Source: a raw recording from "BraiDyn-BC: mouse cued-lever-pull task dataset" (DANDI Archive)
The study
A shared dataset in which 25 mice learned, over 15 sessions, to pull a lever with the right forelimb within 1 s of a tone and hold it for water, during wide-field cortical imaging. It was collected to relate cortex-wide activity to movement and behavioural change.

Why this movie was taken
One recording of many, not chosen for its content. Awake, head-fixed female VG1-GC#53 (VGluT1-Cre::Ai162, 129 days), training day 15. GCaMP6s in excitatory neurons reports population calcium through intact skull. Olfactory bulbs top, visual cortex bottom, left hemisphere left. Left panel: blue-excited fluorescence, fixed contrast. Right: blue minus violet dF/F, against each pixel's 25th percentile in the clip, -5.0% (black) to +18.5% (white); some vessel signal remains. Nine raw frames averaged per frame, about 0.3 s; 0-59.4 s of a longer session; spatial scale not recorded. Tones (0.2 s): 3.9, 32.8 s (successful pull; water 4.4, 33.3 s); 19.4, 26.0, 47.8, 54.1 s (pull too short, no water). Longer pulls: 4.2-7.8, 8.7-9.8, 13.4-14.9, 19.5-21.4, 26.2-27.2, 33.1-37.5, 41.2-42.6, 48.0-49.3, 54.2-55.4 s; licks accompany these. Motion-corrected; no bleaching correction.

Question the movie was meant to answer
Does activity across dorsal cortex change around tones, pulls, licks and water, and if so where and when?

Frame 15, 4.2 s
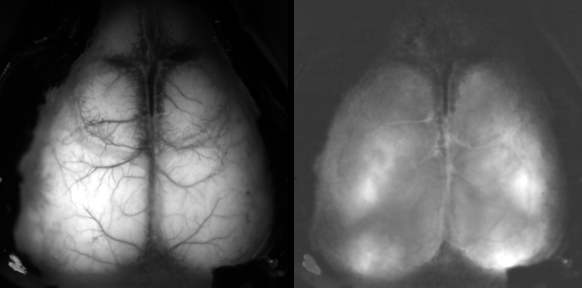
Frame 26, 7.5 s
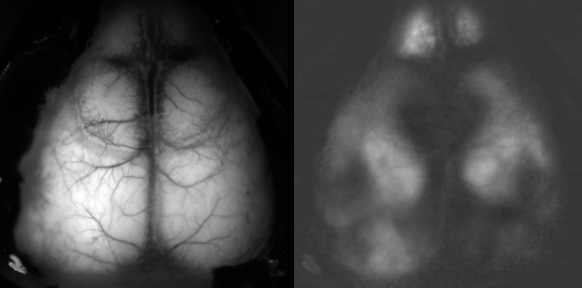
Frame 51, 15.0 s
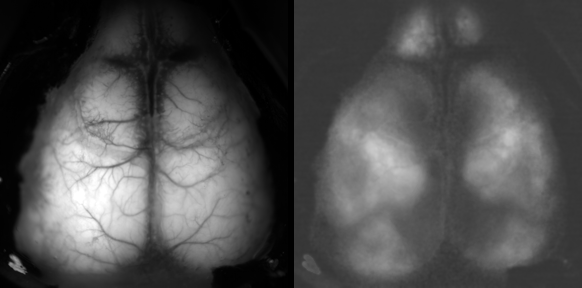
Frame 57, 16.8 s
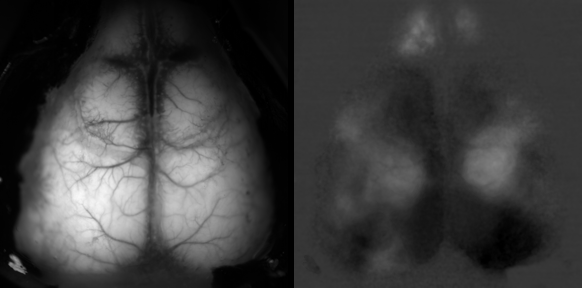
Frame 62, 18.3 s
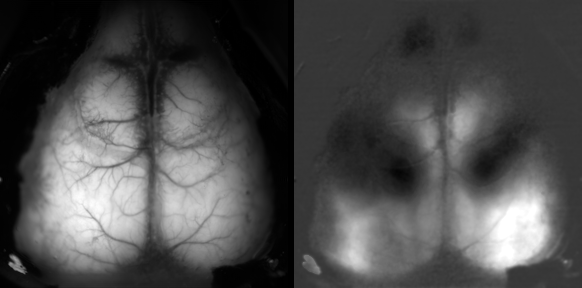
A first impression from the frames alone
Both rewarded trials start from active frontal and barrel cortex; the failed trials start quiet or suppressed. Seen in frames: before the successful 3.9 s trial, medial frontal cortex and posterolateral, probable barrel foci are already raised (clear at 3.3 s). Before the successful 32.8 s trial, frontal, retrosplenial and left barrel populations jump together (32.1 s). Before the failed trials, cortex is quiet at the 19.4 s tone (19.5 s), frontal and somatosensory cortex are below baseline around 26.0 s (26.1 s), and lateral somatomotor cortex is low with only medial areas raised before 47.8 s (46.5-47.4 s). The 54.1 s trial follows a deep somatomotor dip (52.5 s). Inference: the pre-tone state, perhaps whisking, arousal or preparation, may influence whether the pull is held long enough. There are only two successes and four failures, and tones cannot be predicted exactly, so chance or slow drift in engagement is a serious alternative.

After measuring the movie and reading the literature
Cortex before rewarded versus too-short lever pulls
In one minute from one mouse, two brain regions were more active before the two rewarded lever pulls than before the four failed ones, but the whisker-area part was absent in the same mouse on another day and so few trials cannot separate the pattern from chance.

Does cortex differ just before cued lever pulls that earn water and pulls released too soon? The main clip has two rewarded and four failed trials in one mouse. The test the idea needs, all trials with face video, pupil and movement as covariates, could not be run.

Medial frontal cortex speaks against the claim. Its highest pre-tone levels preceded two failures (6.7 and 6.2%, against 5.4 and 4.8% for successes). The trial at 19.4 s did not start quiet; the quiet frame came after the tone began.

What remains in this clip: the probable barrel region was higher before 2 of 2 successes than before 4 of 4 failures (8.9 and 4.9% against at most 2.3%), mainly on the left. It also appears in uncorrected blue fluorescence. Anterolateral frontal cortex separated by only 0.3%, and not in blue alone. The two successes have different maps.

Six trials cannot do better than p = 0.067. Sliding the tone times separates barrel activity 7.5% of the time, and treating 3.9 and 19.4 s as the successes separates as much cortex as the true labels. In the same mouse on day 12, three successes and two failures overlap in barrel activity after registration. Pooling both days and correcting for regions and windows, the smallest p is 0.09.

One result goes the other way. In the last 0.3 s frame before the tone, anterolateral frontal activity was higher in 8 of 8 successes than in all unrewarded trials of the same clip, across four clips and three mice. Corrected p is 0.03 with misses included; held-out successes against true failures give 0.054 uncorrected. I do not rely on it: margins fall to 0.1%, it disappears 0.3 s earlier in three of four clips, and averaging nine raw frames may contribute, because the last frame ended closer to the tone in successes (0-0.1 s) than in the main failures (0.1-0.2 s). Bout length also tracked prior barrel and frontal activity in the main clip, but not on day 12.

Drift, repeats and saturation are excluded. I infer that ordinary spontaneous or movement-related fluctuations happened to precede these tones. A similar barrel rise before an untoned pull at 13.4 s fits that. Whisking, arousal and preparation are untested, and a real effect is not excluded.

The dataset paper, in the parts read, aligns to pull onset and does not split pre-tone activity by outcome. The nearest work reports that cortex-wide phase at a random cue predicts pulling (abstract only). Only hold success by region would be new, and this clip does not establish it.

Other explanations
1. Small whisking, licking or face movements before the tone (about 22%; overlaps the first, names what the activity is). For: focal bilateral barrel-like foci; a similar rise (6.6%) before an untoned, unrewarded pull at 13.4 s. Licks at 4.1 and 33.0 s precede the successful pulls but follow the tone. Against: gross body load mostly 0.2-0.7 before all six tones. Needed test, not runnable: face video, pupil.
2. Real preparation or arousal affecting hold success (about 13%). For: main-clip ordering, last-frame anterolateral 8 of 8, slower pulls on successes (0.3, 0.3 s v 0.1-0.2 s; event times to 0.1 s). Against: medial frontal fails; barrel absent on day 12; last-frame effect gone 0.3 s earlier. Needed test, not runnable: all trials with covariates, cross-validated by mouse.
3. Frame averaging/timing (for the last-frame result): the last pre-tone frame ends 0-0.1 s before the tone in 8 of 8 successes but 0.1-0.2 s before it in 4 of 4 main failures and 0-0.2 s in other unrewarded trials. With event times rounded to 0.1 s, success frames lie closer to, or may slightly include, the tone.
4. Fast anticipatory flicks fail because they are brief; cortex incidental. Day 12 latencies (0.2 v 0.1-0.2 s) make this weak.
5. Time since last pull: unlikely; 4.9 s (32.8 s success) v 4.5-4.8 s; not datable for 3.9 s.
6. Motion or blood-flow artefact: unlikely for barrel, which is also in blue-only, though blue-only is not itself corrected.

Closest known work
Nearest: PMC13738511 / PMC13746218 (both opened; only title and abstract available): the phase of a spontaneous cortex-wide rotational mode when a randomly timed cue arrives predicts whether the mouse pulls the lever. Same: pre-cue cortex-wide calcium state and cued lever behaviour. Differs: pull v no pull and phase, not hold success or regional level. Whether it uses this dataset could not be checked. Left as new, if real: regional level predicting hold success.
PMC7758730 (opened): widefield pre-stimulus 3-6 Hz power, strongest in somatomotor cortex, predicts choice v miss and reaction time, and tracks engagement rather than accuracy; mean fluorescence slightly LOWER before choices, opposite in sign.
PMC9671502 (opened): widefield activity predicts self-initiated rewarded pulls seconds ahead; uncued, timing not success.
PMC10241512 (opened): elevated, desynchronised auditory cortex before the stimulus predicts accuracy only after errors; electrophysiology.
PMC11016285 (opened): pre-stimulus arousal and movement predict performance state; no cortical map.
PMC7142160 (opened): pre-touch widefield activity and movement confounds; no hold outcome.

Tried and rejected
Windows of 0.3, 0.9, 1.2, 2.1 s and windows ending 0.3 and 0.6 s earlier: main barrel separation survives in those inspected for mouse 53 except the 0.9 s window ending 0.6 s earlier keeps it too (2.3 v -0.3), so it is not a frame-edge effect; last-frame anterolateral separation does not survive the shift. Day 12 and rest ROIs re-registered: barrel conclusion unchanged. Blue-only panel: barrel holds, anterolateral and forelimb lose full separation. Joint within-clip permutation with maximum correction: nothing below 0.09 for mouse 53; 0.03 anterolateral and 0.01 forelimb only when misses of a third mouse are added. In mouse 125 alone the last frame reached its minimum p (0.05) in anterolateral, forelimb and retrosplenial ROIs, not at 0.9 s. Bout-length correlation: main only. 'Not real' here means not established beyond chance as written, not proved absent.

